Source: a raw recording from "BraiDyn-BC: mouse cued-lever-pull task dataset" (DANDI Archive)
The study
Water-restricted, head-fixed mice learned over 15 sessions to pull a lever with the right forelimb within 1 s of a tone and hold it for water. The dataset asks how cortex-wide activity relates to movement and to behavioural change during learning.

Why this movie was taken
It is one routine excerpt of many, not chosen for its content; it may be uneventful. Awake male VG1-GC#78 (VGluT1-Cre::Ai162, 207 days), training day 8. GCaMP6s in excitatory neurons reports population calcium, not single cells, through intact skull. Olfactory bulbs top, visual cortex bottom, left hemisphere left (mirroring possible). Left panel: blue-excited fluorescence, fixed contrast. Right: blue minus violet dF/F against each pixel's 25th percentile in the clip, -10.1% (black) to +31.3% (white), so no change is dark grey; some blood-flow signal remains on vessels. The 199 frames cover 0-59.4 s, each averaging 9 raw frames (about 0.3 s), so faster events blur. Scale not recorded. Tones (0.2 s) with successful pulls: 3.8, 43.4 s; water: 4.0, 43.8 s. Lever-pull bouts also occur between tones, e.g. 8.8-9.7, 20.4-22.2, 35.4-37.0, 51.3-54.4 s; lick contacts accompany most bouts. Load-sensor body movement was logged in 2 s bins.

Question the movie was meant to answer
Does activity across dorsal cortex change around tones, pulls, licking, water or other movement, and if so where and when?

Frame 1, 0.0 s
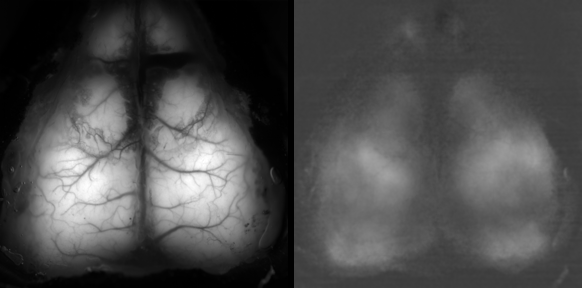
Excitatory neurons of the dorsal cortex carry GCaMP6s here, so each patch of tissue reports the summed calcium of many cells, including their dendrites and axons, as they fire. Both hemispheres are exposed from frontal motor cortex, through somatosensory cortex, to visual cortex at the back, with retrosplenial cortex beside the midline and the olfactory bulbs in front. Dark surface vessels and the midline sinus absorb light; subtracting the violet signal removes much, not all, of their blood-volume contribution. In other work on mice, movement and arousal engage much of this sheet, callosal axons help keep the hemispheres in step, and a learned pull recruits motor and forelimb somatosensory areas. The recording asks whether tone, pull, licking and water do so here.

The cortex is already active, almost 4 s before the first tone. Calcium is raised on both sides in the central somatosensory territory, as an oblique band on the left and a broader field on the right, and again in posterolateral, probably visual, cortex. Frontal motor cortex is only mildly raised, and the medial strip stays near baseline. This roughly symmetric pattern probably reflects spontaneous activity or uncued movement such as whisking or posture shifts; one frame cannot tell which, or whether it is rising or fading.

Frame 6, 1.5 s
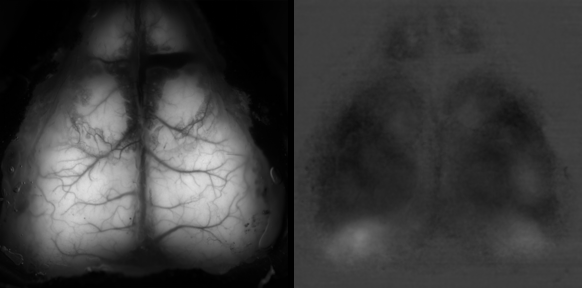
The excitatory network of the sensorimotor cortex is falling quiet, which shows that the opening activity was a transient near its end. Frontal motor cortex drops first, near or below baseline by 0.6 s. Somatosensory activity then shrinks in each hemisphere to a medial patch, perhaps hindlimb or trunk cortex, and an anterolateral one, perhaps face cortex, before fading by 1.2 s. By 1.5 s both territories lie below baseline. The hemispheres fall nearly together, consistent with shared callosal, thalamic or arousal input.

Posterolateral, probably visual, cortex stays active, more strongly on the left, so this is not a uniform shutdown. The olfactory bulbs also brighten from 0.3 to 1.2 s, then dip.

GCaMP6s decays slowly, so firing probably dropped before the signal did. The final trough may reflect reduced firing, but a delayed blood-volume rise that subtraction missed could deepen it. No tone has sounded, so the change is not cue-evoked.

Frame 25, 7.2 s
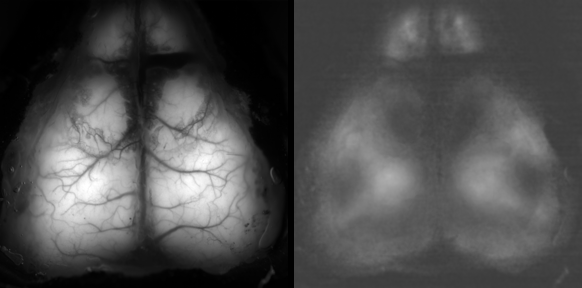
The cortex passes from deep somatosensory suppression through frontal recruitment to broad sensorimotor activity around the rewarded pull, and stays active while pulling continues. By 2.4 s the trough has deepened in both hemispheres and medial frontal cortex starts to rise. Frontal motor cortex pulses at 2.7 s (about 6%), slumps at 3.0 s and is active again by 3.3 s, when somatosensory cortex begins to recover anterolaterally, all before the 3.8 s tone. No pull or lick is recorded yet and body movement is very low, so anticipation, preparation or unsensed movement such as whisking could drive it.

At 4.2 s, just after tone and water and with pulling (from 3.9 s) and licking under way, calcium has recovered across central and lateral somatosensory cortex, plausibly through forelimb and orofacial input. Tone, pull and reward fall too close together to separate, and brightened midline vessels reveal residual blood-flow signal.

By 5.4 s frontal activity has fallen, while medial somatosensory patches, perhaps hindlimb or trunk cortex, are strong, more broadly on the right. They persist to 7.2 s as lateral cortex and the olfactory bulbs rise again. Pulling lasts until 7.1 s and licking until 6.3 s, so continued limb, mouth and postural movement probably sustains this state, with slow GCaMP6s decay contributing.

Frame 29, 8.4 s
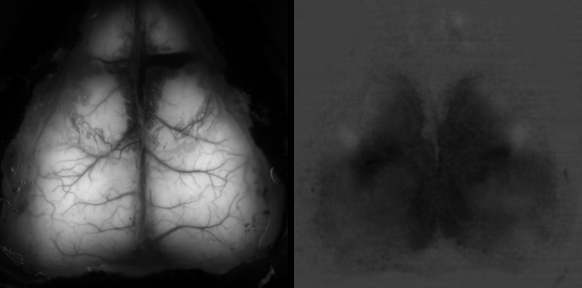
The dorsal cortex shuts down almost as a whole within about 1.2 s, just as the long rewarded pull bout ends (7.1 s). Medial frontal cortex, already low, falls further. The medial somatosensory patches fade from 7.5 s and are nearly gone by 8.4 s, while retrosplenial cortex drops below baseline by 8.1 s. Anterolateral, perhaps orofacial, cortex holds out longest, standing out on both sides at 7.8-8.1 s and only faint at 8.4 s. Lick contacts stopped at 6.3 s, so licking itself does not explain this remnant; jaw or whisker movement without contact, or slow GCaMP6s decay, could.

Unlike at 1.5 s, visual cortex falls too, and the olfactory bulbs dim alongside the cortex. Such bilateral breadth suggests a shared loss of movement-related or arousal drive as pulling stops. Raw fluorescence also dims, so the subtraction alone did not create the fall, but delayed blood-volume increase could deepen it, and the midline vessel pattern shows residual vascular signal.

No tone sounds here, and the next pull bout begins only at 8.8 s, so the low state lies between two bouts.

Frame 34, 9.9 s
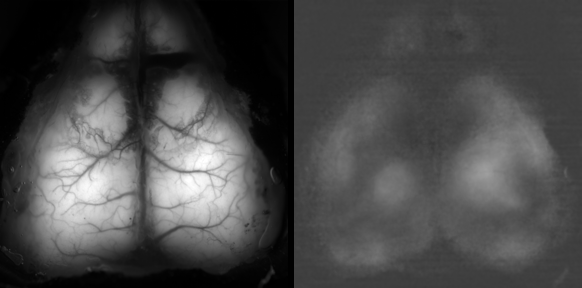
The cortex reactivates in a medial-to-lateral sequence around an uncued pull bout (8.8-9.7 s), so this recruitment needs neither tone nor reward. At 8.7 s retrosplenial and medial frontal neurons rise along both sides of the midline while somatosensory cortex stays deeply suppressed. That frame may span pull onset, so preparation, arousal and early movement cannot be separated.

By 9.0 s frontal motor and lateral, perhaps orofacial, cortex have joined. Medial frontal and retrosplenial signals then decline as activity shifts into somatosensory cortex: a compact medial patch on the left and a larger, stronger field on the right, both still growing at 9.9 s as the bout ends. Posterolateral, probably visual, cortex also rises. Limb, trunk and mouth feedback plausibly sustains this late phase, with slow GCaMP6s decay adding to it.

The right bias is not the simple contralateral pattern expected for a right-forelimb pull, though possible mirroring prevents firm interpretation. The olfactory bulbs dip until 9.6 s, out of step with cortex, perhaps through sniffing changes or residual blood flow.

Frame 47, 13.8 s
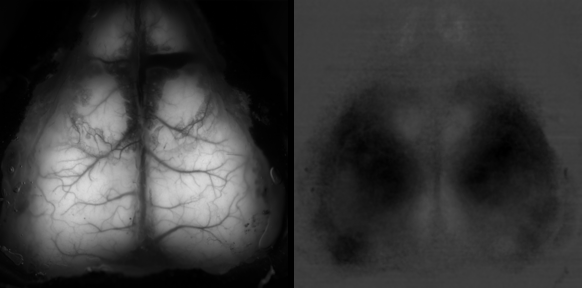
The cortex runs through another full cycle of quiet and recruitment, and this one too brackets an uncued pull bout (11.4-12.3 s, with licking from 11.6 s), so the medial-first order at 8.7-9.9 s recurs with pulling. Somatosensory activity is fading at 10.5 s, and nearly the whole sheet is below baseline at 11.1 s, apart from small paired anterolateral frontal patches. As pulling starts at 11.4 s, retrosplenial and anterolateral frontal neurons rise while somatosensory cortex is still suppressed. Retrosplenial calcium peaks at 11.7 s, at about 12%, and by 12.0 s frontal motor and lateral cortex are active with it on both sides. At 12.6 s activity has moved into somatosensory and visual cortex, and by 13.2 s mainly visual cortex and the olfactory bulbs remain.

At 13.8 s somatosensory cortex is deeply suppressed, while medial frontal and retrosplenial neurons have recovered slightly, much as at 8.7 s.

The lows at 8.4-8.7 and 11.1 s each fall just before a pull, so the cycle may be paced by pulling: quiet beforehand, recruitment at onset, then limb and mouth feedback. In other work, rewarded self-initiated lever pulls by mice also follow a decline in cortical activity [PMC9671502]. A spontaneous rhythm that sets when the mouse pulls would look similar, and delayed blood-volume changes may deepen the lows.

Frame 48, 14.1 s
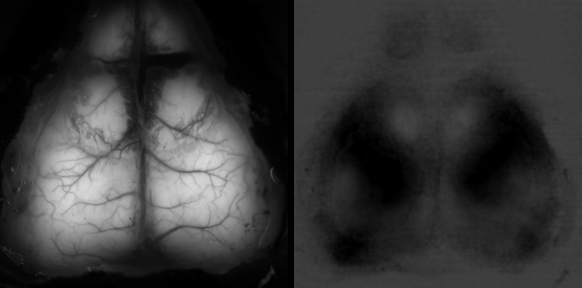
The somatosensory cortex sinks further while medial frontal cortex holds its small recovery, so the low at 13.8 s had not yet reached its floor and the sheet is not recovering as one unit. In each hemisphere the suppressed territory sharpens into an oblique band from anterolateral, perhaps orofacial, cortex to medial, perhaps limb and trunk, cortex. Its core now reaches the display floor, hiding its full depth. Cortex just lateral to the band lifts slightly, more clearly on the left, whereas the far posterolateral patches darken on both sides.

Retrosplenial cortex slips back as medial frontal patches stand out, which weakens my comparison with the joint medial rise at 8.7 s. Reduced thalamic or movement-related drive to somatosensory cortex is a plausible cause, with slow GCaMP6s decay and delayed blood volume extending the trough. The olfactory bulbs swing from above to below baseline, possibly reflecting sniffing changes or residual blood flow. No tone or listed pull occurs here.

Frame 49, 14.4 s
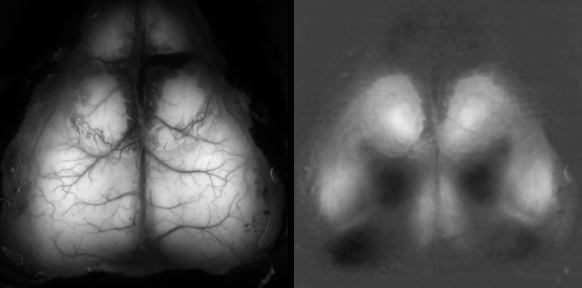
Frontal motor cortex ignites on both sides within a single 0.3 s step, from just below baseline to about 20%, as an uncued pull bout begins (14.4-15.0 s, licking from 14.5 s). A network-wide burst, not a gradual drift, therefore ends the low state. The strongest calcium rise is centred on the medial frontal patches that stood out at 14.1 s, so those neurons probably led it. The lateral cortex that had begun to lift, perhaps whisker or auditory, also becomes strongly active, and retrosplenial cortex rises more modestly along the midline.

The suppressed somatosensory band loses its anterolateral part and shrinks to a compact medial patch, perhaps limb and trunk cortex, while posterolateral visual cortex and the olfactory bulbs stay low. This selectivity argues against a uniform arousal signal, and the speed favours synchronized firing over slow blood-volume change.

Medial frontal cortex about 1 mm from the midline includes whisker motor cortex, which drives whisking and is densely connected with barrel cortex [PMC5196025], so whisking that accompanies the pull could activate this pair; no whisker record tests it.

The frontal, lateral and retrosplenial pattern resembles 9.0 and 12.0 s, both also during pulls, so my doubt at 14.1 s about a shared sequence now looks premature. Pull command, licking and unrecorded movement cannot be separated within this frame.

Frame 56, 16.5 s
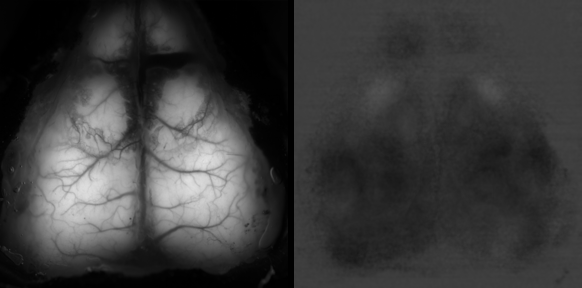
The cortex completes another cycle around a brief pull bout (14.4-15.0 s): the frontal burst hands activity to somatosensory cortex, then nearly the whole sheet falls quiet by 16.5 s. Frontal, lateral and retrosplenial signals are already fading at 14.7 s while the suppressed medial somatosensory patches fill in, leaving a broad, modest rise at 15.0 s. By 15.6 s the pattern has inverted: frontal cortex is near or below baseline, and the oblique somatosensory band is weakly active on both sides. The lateral cortex that joined the burst sinks next, and by 16.2 s activity remains mainly in posterolateral, probably visual, cortex on the right and the olfactory bulbs, which dip at 16.5 s.

The same succession followed the bouts at 8.8 and 11.4 s, so cycles about 3 s apart match the spacing of pulls and need not be an intrinsic wave. Somatosensory activity outlasts pulling by about 1 s, consistent with limb feedback plus slow GCaMP6s decay; lost movement-related or thalamic drive, or inhibition, may then end the phase, with delayed blood volume deepening the trough. Small anterolateral frontal patches stand out on both sides in this low, as they did at 10.8-11.1 s, more lateral than those at 14.1 s.

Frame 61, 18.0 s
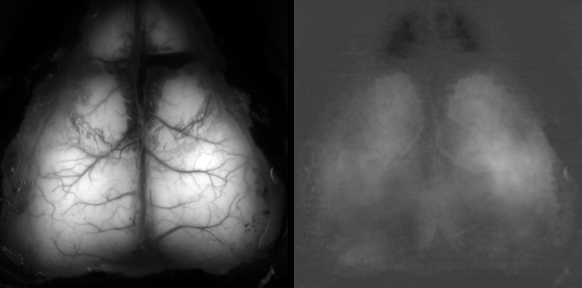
The cortex recruits from the midline outward before and into an uncued pull bout (17.7-18.7 s), moving from deep somatosensory suppression to broad activity within 1.5 s. At 16.8 s, almost a second before pulling, retrosplenial neurons rise to about 8% and medial frontal neurons more weakly, together on both sides, much as at 8.7 s, while the anterolateral frontal patches fade. Retrosplenial activity sinks back below baseline by 17.4 s. This pulse precedes any recorded pull or lick, so preparation, an arousal shift or unsensed whisking could produce it. Somatosensory cortex reaches its floor at 17.1 s, about 3 s after the previous one.

Frontal motor cortex builds on both sides from 17.4 s and is clearly active as pulling starts at 17.7 s. A right lateral somatosensory focus, perhaps whisker or face cortex, joins then and by 18.0 s dominates, while the left rises more weakly. Raw fluorescence brightens there too, supporting real calcium entry.

Pull commands, licking (from 17.8 s) and limb and mouth feedback plausibly drive this second stage. The right bias, also seen at 9.9 s, is not the contralateral pattern expected for a right forelimb, unless the picture is mirrored; one-sided posture could also contribute. The olfactory bulbs stay low, out of step with cortex.

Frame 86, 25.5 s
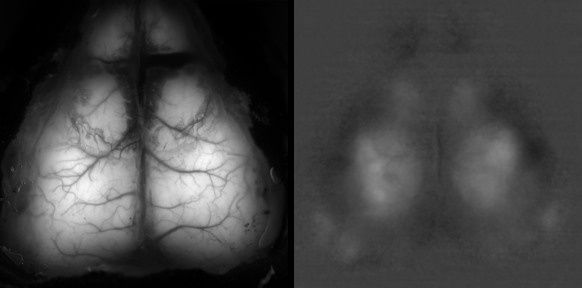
Somatosensory cortex peaks with one uncued pull bout, builds again through a second (20.4-22.2 s), and is strongest after that bout ends, when body movement is greatest. Around the end of the earlier bout (17.7-18.7 s) it reaches about 19% on the right at 18.6-18.9 s. By 19.2 s frontal activity is fading, and by 20.1 s the somatosensory signal has fallen without the deep suppression seen at 8.4 s, so a full trough need not precede pulling.

During the second bout, at 21.6 s, a broad right field and smaller left medial and lateral foci are active. By 23.1 s an intense right anterolateral focus, perhaps forelimb cortex, joins strong medial patches, which reach about 19-24% at 24.0 s. Anterolateral frontal cortex falls below baseline by 24.3 s and lateral cortex by 25.2 s. Medial somatosensory activity drops steeply to about 6% at 25.2 s, and at 25.5 s it and medial frontal cortex are edging up.

No pull or lick is listed after 22.2 s, but body movement averages more than twice the session mean at 22-24 s and falls to 0.3 at 24-26 s. Whole-body or postural movement therefore probably drives this peak, with GCaMP6s decay prolonging it. Because no water was delivered, such activity need not reflect reward. The olfactory bulbs are raised with somatosensory cortex from 21.6 to 24.3 s, so they are not consistently out of step.

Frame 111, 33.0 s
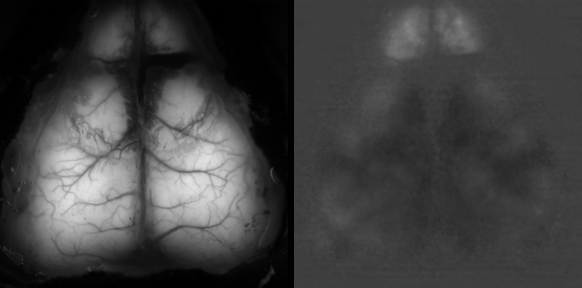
The cortex swings between activation and quiet through three uncued pull bouts (25.8-26.4, 28.0-28.6, 31.0-31.8 s), each with licking, and successive bouts engage different territories. In the first, frontal motor cortex joins already active medial somatosensory patches at 25.8 s; the patches reach about 16-19% by 26.7 s, with raw fluorescence brightening too.

By 27.9 s this collapses, with visual cortex lowest, especially on the right. The second bout brings only modest frontal (28.2 s) and somatosensory activity, about 9% at 28.5-29.1 s. A broad trough at 30.3 s is deepest on the left and relatively spares medial frontal cortex.

At the third onset, medial frontal and lateral cortex, perhaps whisker motor and whisker sensory, ignite together on both sides within one 0.3 s step at 30.9 s (about 14%), while medial somatosensory cortex stays suppressed. This repeats the 14.4 s burst, so that pattern recurs at pull onset, though most pulls lack one so strong. At 31.8 s nearly the whole sheet is active, strongest laterally, before a shallow, mainly medial low at 33.0 s.

The shared rises suggest movement or arousal drive; the changing troughs suggest regional inhibition or sensory input, with delayed blood volume contributing. The olfactory bulbs peak at 29.4 and 32.7 s, about 1.5 s after pull onset and as cortex fades, perhaps through sniffing.

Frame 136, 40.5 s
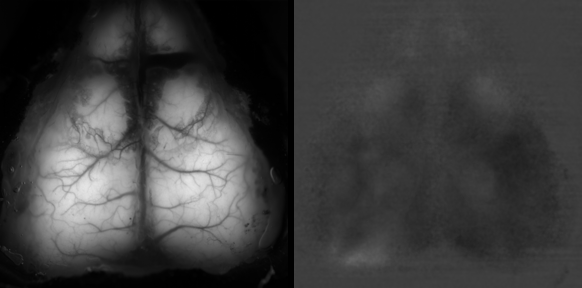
The cortex repeats the frontal-to-somatosensory sequence around an uncued pull bout (35.4-37.0 s), and more weakly around a brief one (38.9-39.4 s), then quiets before the next tone. At 34.2 s somatosensory neurons are deeply suppressed on both sides, while the frontal midline is less affected. Frontal motor cortex is slightly raised by 34.8 s, about 0.6 s before pulling, which leaves room for preparation. As pulling begins at 35.4 s, frontal motor and lateral cortex are active, yet medial and anterolateral somatosensory patches remain low. By 36.6 s frontal activity has faded and somatosensory and visual cortex are strongly raised; raw fluorescence brightens too, supporting real calcium entry. Limb and mouth feedback could drive this phase, and the order resembles 14.1-15.6 s, which also held a pull, so the sequence accompanies pulling repeatedly.

At 38.1 s nearly the whole sheet, including frontal cortex, is low, possibly reflecting reduced movement or arousal after the bout. A modest bilateral rebound at 39.3 s coincides with the brief pull and its licking, then fades by 40.5 s, leaving small anterolateral frontal patches and a left posterior, probably visual, focus. The olfactory bulbs are raised with somatosensory cortex at 36.6 s but low during the rebound, as expected if their response trails pull onset by a second or more.

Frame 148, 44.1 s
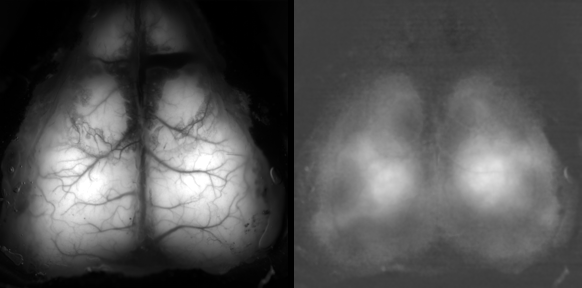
The second successful tone trial reaches a cortex already in a somatosensory-active phase, and the sheet then activates broadly. At 41.1 s nearly all of it is deeply suppressed, most strongly in lateral and right anterolateral cortex, with the midline relatively spared. Anterolateral frontal cortex rises first, at 41.4 s, and by 41.7 s frontal, somatosensory and retrosplenial neurons have rebounded together. Lick contact is recorded at 41.5-41.7 s but no pull, so broad recruitment does not require lever movement. Activity then settles into medial somatosensory patches, perhaps limb and trunk cortex, with visual cortex and the olfactory bulbs rising too, while anterolateral frontal cortex falls below baseline by 42.9 s. Body movement is above average at 42-44 s, which could sustain the patches.

Around the tone (43.4 s) the patches remain strong, larger on the right, while frontal cortex is still low. By 44.1 s, after the pull began (43.7 s) and water arrived, frontal and lateral cortex have risen on both sides, the patches have intensified and the bulbs have returned to near baseline. Pull commands, limb feedback, licking and reward could all contribute.

Frontal activation immediately preceded the first tone but not this one, so the rise at 3.3 s was probably not preparation required for success. The broad recruitment after the tone is shared by both trials, but pulling also begins then and uncued pulls bring similar recruitment, so a tone response cannot be isolated.

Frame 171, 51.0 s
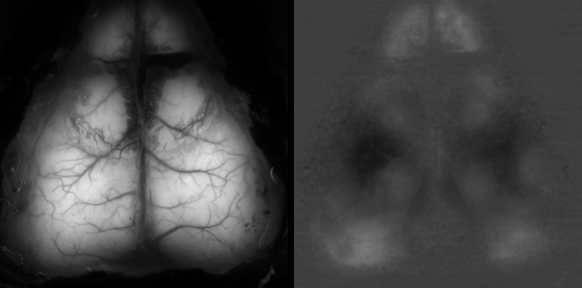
The sensorimotor cortex climbs to a strong, right-biased peak during the long rewarded pull bout (43.7-47.4 s), then disengages in stages. From 45.0 s frontal, lateral and retrosplenial cortex climb with somatosensory cortex; at 45.9 s medial frontal cortex reaches about 15% on the left and 19% on the right, retrosplenial cortex about 14%, and right somatosensory cortex the display ceiling. Sharply outlined vessels show that residual blood-flow signal contributes, but raw fluorescence brightens by a similar amount, supporting real calcium entry. An intense right anterolateral focus, perhaps forelimb cortex, stands out with the medial patches, much as at 23.1 s without reward. Body movement is well above average, so pulling, posture and licking probably sustain this state, with reward inseparable.

Activity becomes more symmetric at 47.4 s as pulling stops, then by 48.6 s remains mainly in far anterolateral, perhaps orofacial, foci, as at 7.8-8.1 s. Both rewarded trials thus end with lingering lateral activity, but lick contacts ended about 1.5 s earlier each time, so mouth movement without contact, or another cause, is needed.

Medial patches rebound to about 13% at 49.5-49.8 s with another brief pull and licking (48.9-49.7 s). By 51.0 s anterolateral somatosensory cortex is deeply suppressed on both sides, while visual cortex and the olfactory bulbs stay raised. This low precedes the 51.3 s pull bout, as lows preceded many earlier bouts.

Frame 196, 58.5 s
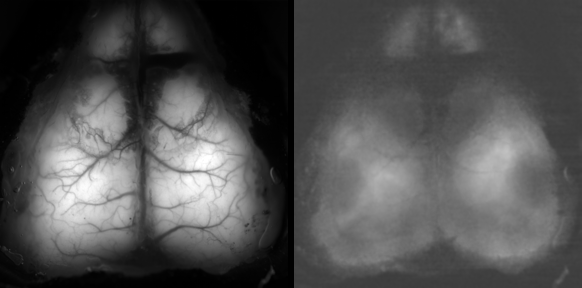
The cortex activates broadly during an uncued pull bout (51.3-54.4 s), collapses after it, then is recruited again through another bout (56.3-57.7 s) and stays strongly active once it ends. At 52.2 s the right anterolateral focus, perhaps forelimb cortex, dominates with a left medial patch and raised retrosplenial cortex; raw fluorescence brightens on the right, supporting calcium entry. By 53.4 s this focus has faded while the medial patches persist, and by 54.6 s activity is broad and nearly symmetric, with strong olfactory bulbs.

At 56.1 s almost the whole sheet is low, deepest anterolaterally, perhaps from lost movement or arousal drive. Medial patches rebound by 57.3 s during the second bout and its licking. By 58.5 s, 0.8 s after pulling stops, somatosensory and visual cortex are strongly raised, with the right anterolateral focus again prominent. As at 23.1 s, that focus outlasts a bout, so it is not tied to lever movement alone; posture or other limb movement could drive it.

A lateral patch, perhaps auditory or whisker cortex, stays relatively low while surrounding cortex is active. Lateral cortex rose with the frontal bursts at 14.4 and 30.9 s, suggesting that it belongs to the pull-onset phase of the cycle.

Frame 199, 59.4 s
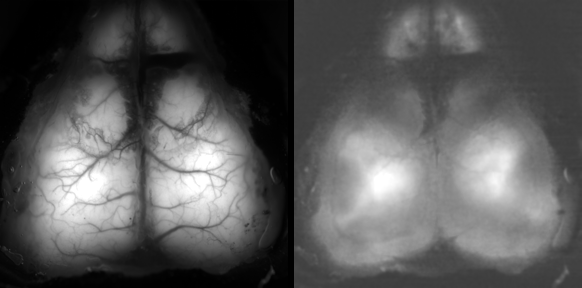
The somatosensory cortex climbs to one of its strongest states of the clip as another uncued pull bout begins (59.0 s), and it is still rising when recording ends. Activity changes little by 58.8 s, when somatosensory cortex already stands near 18%, with the right anterolateral focus slightly ahead. With pulling, the medial patches, perhaps limb and trunk cortex, then intensify steeply on both sides, to about 29% on the left and 24% on the right. By 59.4 s the left patch reaches the display ceiling, and on the right the peak has spread from the anterolateral focus into more posterior tissue. Raw fluorescence brightens too, supporting real calcium entry, though GCaMP6s also sums successive firing.

The left patch now dominates, so the right bias I noted repeatedly is not a fixed property of this state; changing posture or limb input could shift the balance. Medial frontal and retrosplenial neurons rise modestly and the olfactory bulbs strongly, suggesting added arousal or sniffing, while the lateral patch stays relatively low. Because the state was already strong before 59.0 s, pulling probably adds to it rather than starts it; body movement is above average here and could supply the rest.

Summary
Excitatory neurons across the dorsal cortex work as a linked network whose activity closely follows the mouse's pulling. Thalamic input, callosal connections and arousal probably keep the hemispheres nearly in step. GCaMP6s reports summed calcium, with slow decay and some residual blood-flow signal.

Opening sensorimotor activity collapsed by 1.5 s. Thereafter, a low often preceded a pull bout, frontal, lateral and sometimes retrosplenial recruitment marked its start, and somatosensory and visual activity followed before quiet returned (8.7-10.5, 11.1-13.8, 14.1-16.5, 34.2-38.1 s). The strongest frontal and lateral bursts came at pull onset at 14.4 and 30.9 s, and a broad peak came late in the second rewarded bout (45.9 s).

Somatosensory activity also outlasted pulling. It was strong at 23-24 s, when body movement was greatest, and ended near its maximum as a new bout began (59.4 s).

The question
Yes for pulling, with its accompanying licking. At all 15 pull onsets before the last one, average calcium across the sheet was higher shortly after onset than before, by about 7% on average. Frontal cortex reached half its rise at about onset, and medial somatosensory cortex about 0.3 s later, though frames are only 0.3 s. Thirteen of these bouts were uncued, so neither tone nor water is needed. Somatosensory activity also rose and fell with body movement in the 2 s bins (r about 0.7). It could rise without a pull (41.4-42.9 s, with one brief lick contact).

Tone and reward effects remain unresolved: both tones were followed at once by pulling, and frontal (3.3 s) or somatosensory (42.9 s) activity preceded them. Licking overlapped nearly every bout. These links are correlations; command, feedback and arousal are not separated.

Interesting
1. Cycles about 3 s apart between 8.4 and 20 s match the spacing of pulls. The mouse's pulling may pace the cortex, or a cortical rhythm may set when it pulls. In other work, rewarded self-initiated pulls by mice follow a cortical decline [PMC9671502]. Confidence in the coupling is high, in its direction low; full-session analysis and lever lock-out periods would test it.

2. The frontal and lateral bursts at 14.4 and 30.9 s resemble joint whisker motor and sensory activation, so vigorous whisking at pull onset is a candidate. Confidence in the pattern is high, in the cause low. Whisker video would test it; raw-rate frames and electrophysiology would exclude the brief abnormal discharges reported in some GCaMP6 mouse lines [PMC5604087].

3. Some activity came before recorded movement: frontal cortex at 2.7-3.3 s, a retrosplenial pulse at 16.8 s, and paired anterolateral frontal patches in lows at 10.8-11.1, 16.5 and 40.5 s. Preparation is possible, but not every pull had it. Face video, atlas registration and local silencing would help.

4. The olfactory bulbs typically peaked about 1.5 s after pull onset, later than most of the cortex. Sniffing may drive them; confidence is moderate because vascular signal remains. Respiration recording and separate violet-channel analysis could test this.

